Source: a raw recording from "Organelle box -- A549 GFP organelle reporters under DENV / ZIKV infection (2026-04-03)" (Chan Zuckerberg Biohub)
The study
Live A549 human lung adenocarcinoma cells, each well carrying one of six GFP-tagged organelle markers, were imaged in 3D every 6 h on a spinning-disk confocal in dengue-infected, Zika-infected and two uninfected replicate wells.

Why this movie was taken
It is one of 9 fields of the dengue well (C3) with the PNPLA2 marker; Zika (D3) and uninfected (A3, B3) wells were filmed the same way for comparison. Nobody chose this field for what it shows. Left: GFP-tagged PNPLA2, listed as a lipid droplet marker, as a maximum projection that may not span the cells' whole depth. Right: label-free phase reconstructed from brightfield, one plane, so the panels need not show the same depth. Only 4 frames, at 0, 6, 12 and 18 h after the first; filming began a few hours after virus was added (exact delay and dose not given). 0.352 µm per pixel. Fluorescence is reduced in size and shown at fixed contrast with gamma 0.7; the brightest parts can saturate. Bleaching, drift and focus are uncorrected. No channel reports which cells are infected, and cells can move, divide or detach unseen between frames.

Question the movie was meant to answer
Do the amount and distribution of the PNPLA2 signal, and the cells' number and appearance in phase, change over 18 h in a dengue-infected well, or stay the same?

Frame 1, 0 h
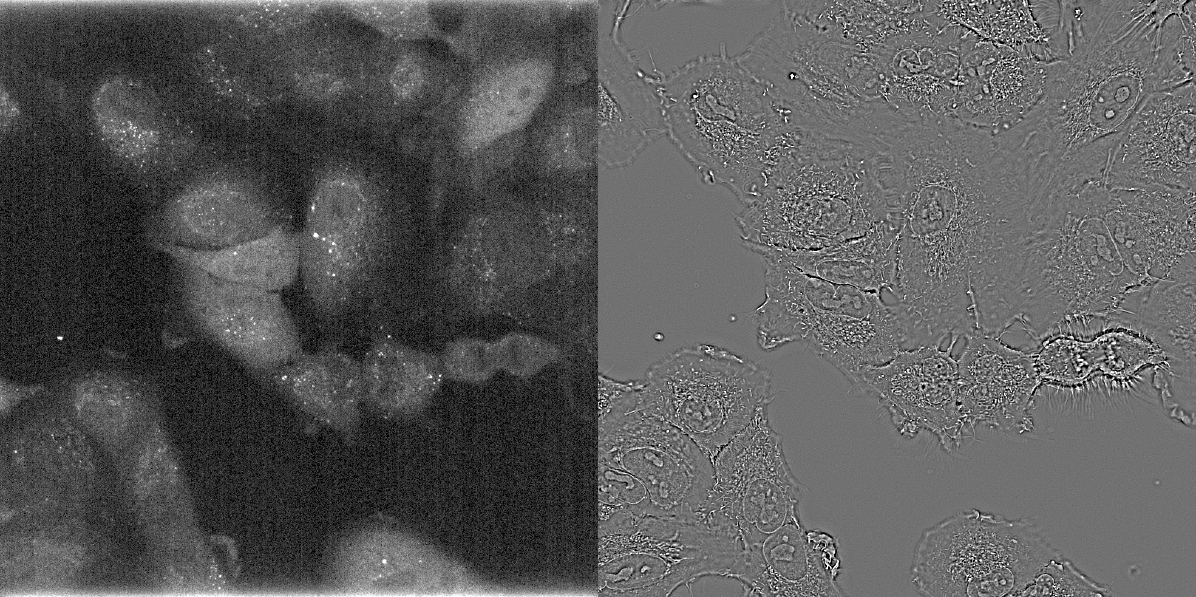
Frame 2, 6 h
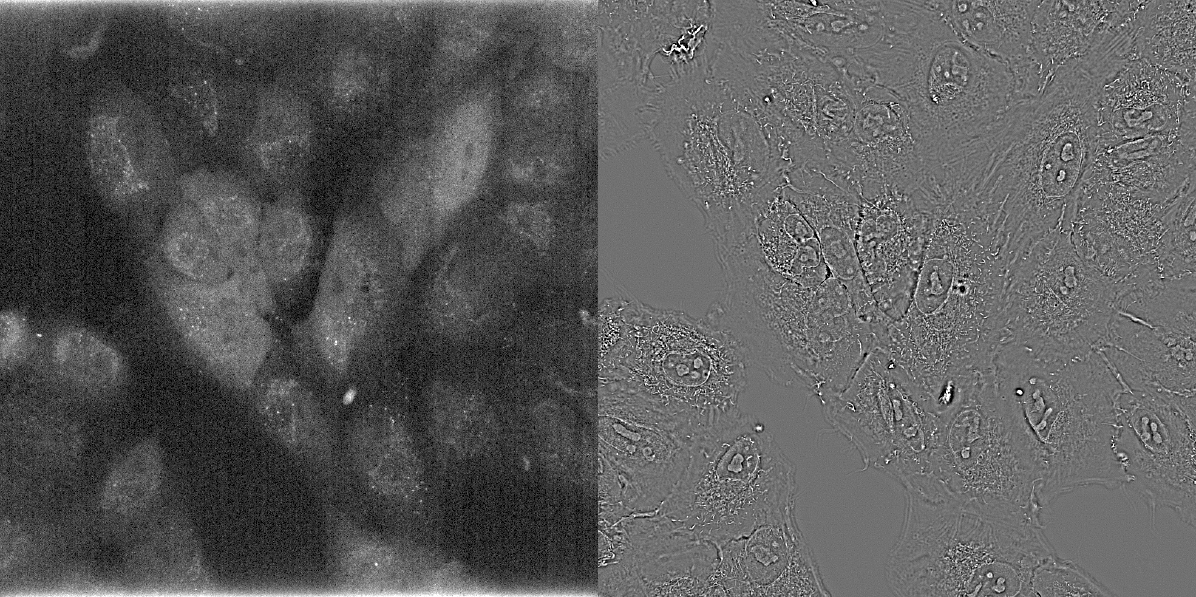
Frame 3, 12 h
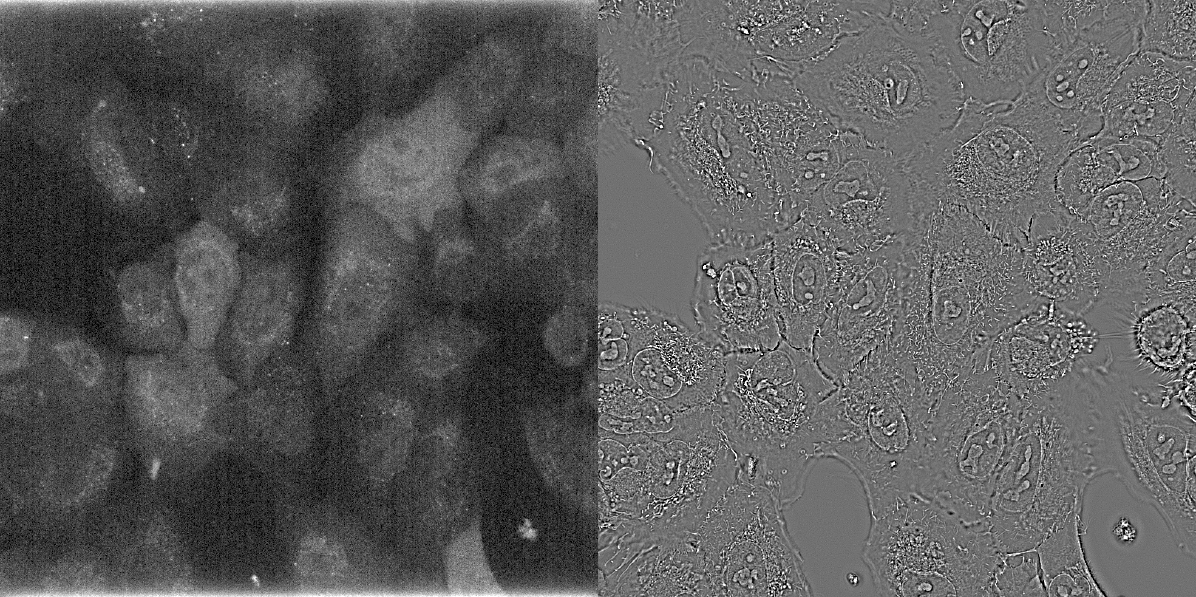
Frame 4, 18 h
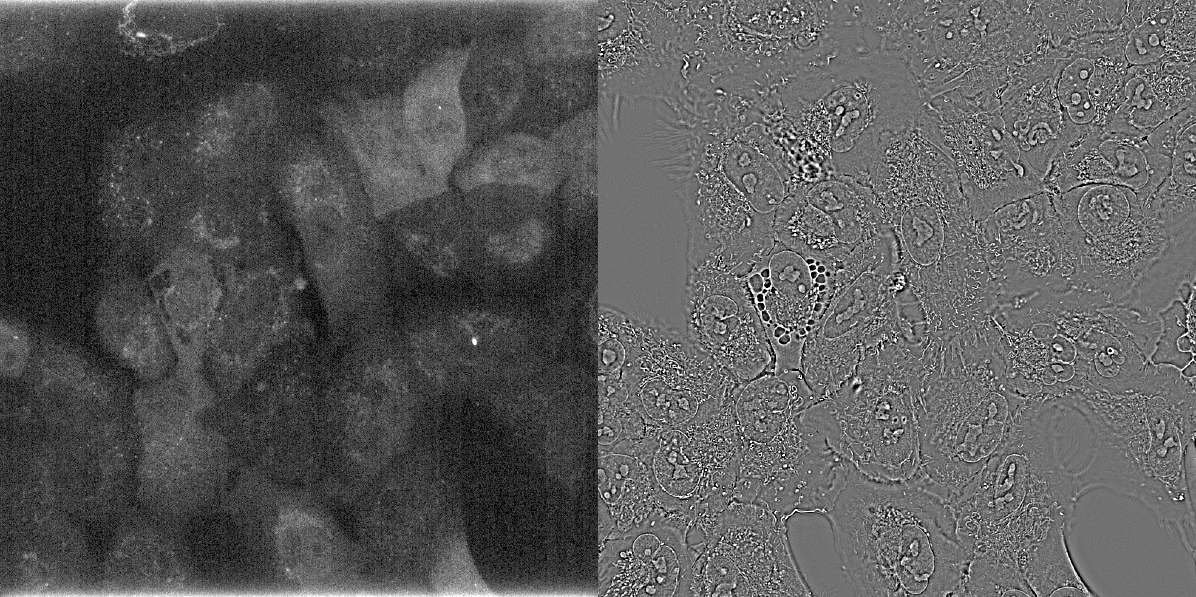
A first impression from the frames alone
One cell fills with PNPLA2-excluding vacuoles within one 6 h interval while its nucleus stays intact. Seen: the cell in this place has smooth, even PNPLA2 haze at 12 h. At 18 h round compartments line both flanks of its nucleus, the larger ones are dark holes in the haze, and the nucleus keeps its outline. Known: flaviviruses can swell ER into vacuoles in other cells, and methuosis-like macropinosome swelling or endolysosomal swelling also leaves nuclei intact for hours. Inference: lack of an enzyme-coated rim and an optically thin interior argue for fluid-filled compartments over large lipid droplets. Viral cause is unproven because infection is unmarked and only one cell is clearly affected.

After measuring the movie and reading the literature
Dengue-well cells fill with watery bubbles between 12-18 h
At 18 h of filming, about five lung cells in three of three fields from one dengue-exposed well were packed with round bubbles that look watery rather than fatty, against none in two uninfected fields and one Zika field; whether the virus caused it was not tested.

What could not be tested comes first: no channel marks infection, no lipid dye or ER or endosome marker is in these cells, there is one dengue well, and scoring was by eye and not blind.

What is seen is clear. A cell in the dengue well went from ordinary granular cytoplasm at 12 h to one packed with round bubbles at 18 h, its nucleus still outlined. It is the same cell: same place, same neck onto the cell below, same pair of large and small nucleoli.

The bubbles are real compartments. Phase outlines coincide with holes in the PNPLA2 haze: of 225 displacements of the phase mask, GFP is lowest at the true one. Sixteen bubbles of 2 µm or more hold about 0.65 of the surrounding GFP; 21 smaller ones 0.88, and 5 of all 37 show no exclusion. Median rim/surround is 0.96, though 5 small ones exceed 1.1. The interiors are phase-dark, whereas PNPLA2 puncta lie near phase-bright spots (a weak test), so water is a better reading than fat.

Processing could not easily create this. A maximum projection fills holes rather than making them, so it dilutes the exclusion and may hide a thin coat. Phase reconstruction can add bright rims by ringing and can invert contrast out of focus, so rims are not evidence of a membrane; but nuclear edges and neighbours are in focus. The 6 h gap hides how fast the change was.

The first reader's 'only one cell' is too narrow. At 18 h there are two more such cells in DENV_3 and two in DENV_7: about five cells, 3 of 3 dengue fields. I saw none in 2 of 2 uninfected fields, none in 1 of 1 Zika field, and none at 12 h in any. Counted by well this is one dengue well against three others. The automatic detector did not reproduce the contrast cleanly: it also flagged debris in the Zika field and, when loosened, granular cytoplasm in uninfected fields. A dengue link is likely, about 65%, not shown.

The membrane is unknown. Zika is reported to cause ER-derived vacuolation, dengue-2 enlarges ER visible without labels, and vacuolized dengue-3 infected glioblastoma cells are in print. Swollen ER is my first choice; macropinosomes or endolysosomes are the main rival. NCLN and LAMP1 wells of the same archive could decide, but were not available.

No source paper was found. Vacuolation by flaviviruses is known; what is left is its live timing in A549 and PNPLA2 exclusion. The apparent dengue-Zika difference rests on one Zika field.

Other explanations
1. Large lipid droplets: about 8%. Against: phase-dark interiors while nuclear edge and nucleoli are in focus; no GFP coat on larger ones. For: oil would also exclude cytosolic GFP, PNPLA2 need not coat every droplet, and no lipid dye was used.
2. Macropinosome or endolysosomal swelling (methuosis-like; A549 can do this with a drug, PMC9267113, abstract only): about 35-40% as membrane origin. For: smooth round compartments at the cell margin, intact nucleus. Not separable from ER here.
3. Well effect or sporadic vacuolation unrelated to virus (medium, crowding, light, bystander signalling): about 35%. For: n = 1 dengue well. Against: none in three non-dengue fields at the same times, including crowded uninfected1_8.
4. Gaps between retracting cells: below 5% for the main cell; plausible for the big angular chamber in DENV_7 and the right-edge cell, which were not relied on.
5. Out-of-focus debris imitating holes: excluded for the main cell; it does explain ZIKV_6 detector hits.
6. A different cell moved in: below 5% (nucleolar pattern and neck match).

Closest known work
Nearest paper opened: PMC3366941 (passages read): dengue-2 grossly enlarges an ER visible in DIC at 12 h, absent from mock and neighbouring uninfected cells. Same: dengue, label-free contrast, cell-restricted. Differs: fixed 2fTGH cells, viral antigen stained; passages read did not describe discrete round vacuoles. Left as new: live timing (inside one 6 h gap) in A549 and GFP-PNPLA2 exclusion from the larger vacuoles.
PMC10476378 (passages read): vacuolized dengue-3 infected U251 cells with hypertrophic ER in EM. So dengue vacuolation itself is not new. Differs: glioblastoma, fixed.
PMC6971992 (passages read): review of ER-derived Zika vacuoles by time-lapse and EM. Differs: Zika, review.
PMC7508361 (passages read): Zika in human myoblasts, vacuolation by EM at 48 h. Differs: virus, cell, fixed EM.
PMC5470047 (Monel 2017, Zika massive vacuolization): tried, not in the open collection; known only through citations.
PMC11496782 (opened): label-free live JEV-infected Vero; perinuclear dark ovals are convoluted membranes. Differs: not clear bubbles.
PMC11721386 (passages read): review; virions accumulate in dilated ER cisternae; no vacuolation passage found.
PMC8121593 and PMC9267113 (abstracts only): dengue exposure vacuolates monocytes; drug-induced methuosis in A549.

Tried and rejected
Automatic counting of clusters of dark rimmed objects went against a clean contrast. At the strict setting it flagged 18 h of DENV_1 and DENV_3 but also ZIKV_6 at 12 and 18 h, which by eye are a rounded or floating cell and debris. At looser settings it flags uninfected fields too (e.g. UN2_4 and UN1_8 at 18 h, threshold 85), and at the loosest it fires on granular cytoplasm in every movie. It is no frequency measure; counts are by eye and not blind.
A shuffled tile sheet was made only for 12 h: no vacuolated cell seen; conditions could still be recognised from earlier views.
Polygonal pale shapes in DENV_7 at 6 h are lobed nuclei. Small dark dots in big flat cells of uninfected2_4 are dispersed vesicles, not a collar, but show that phase-dark vesicles exist without virus. A first GFP measurement failed from a panel-width error, redone in a check. Cell denominators were not counted.

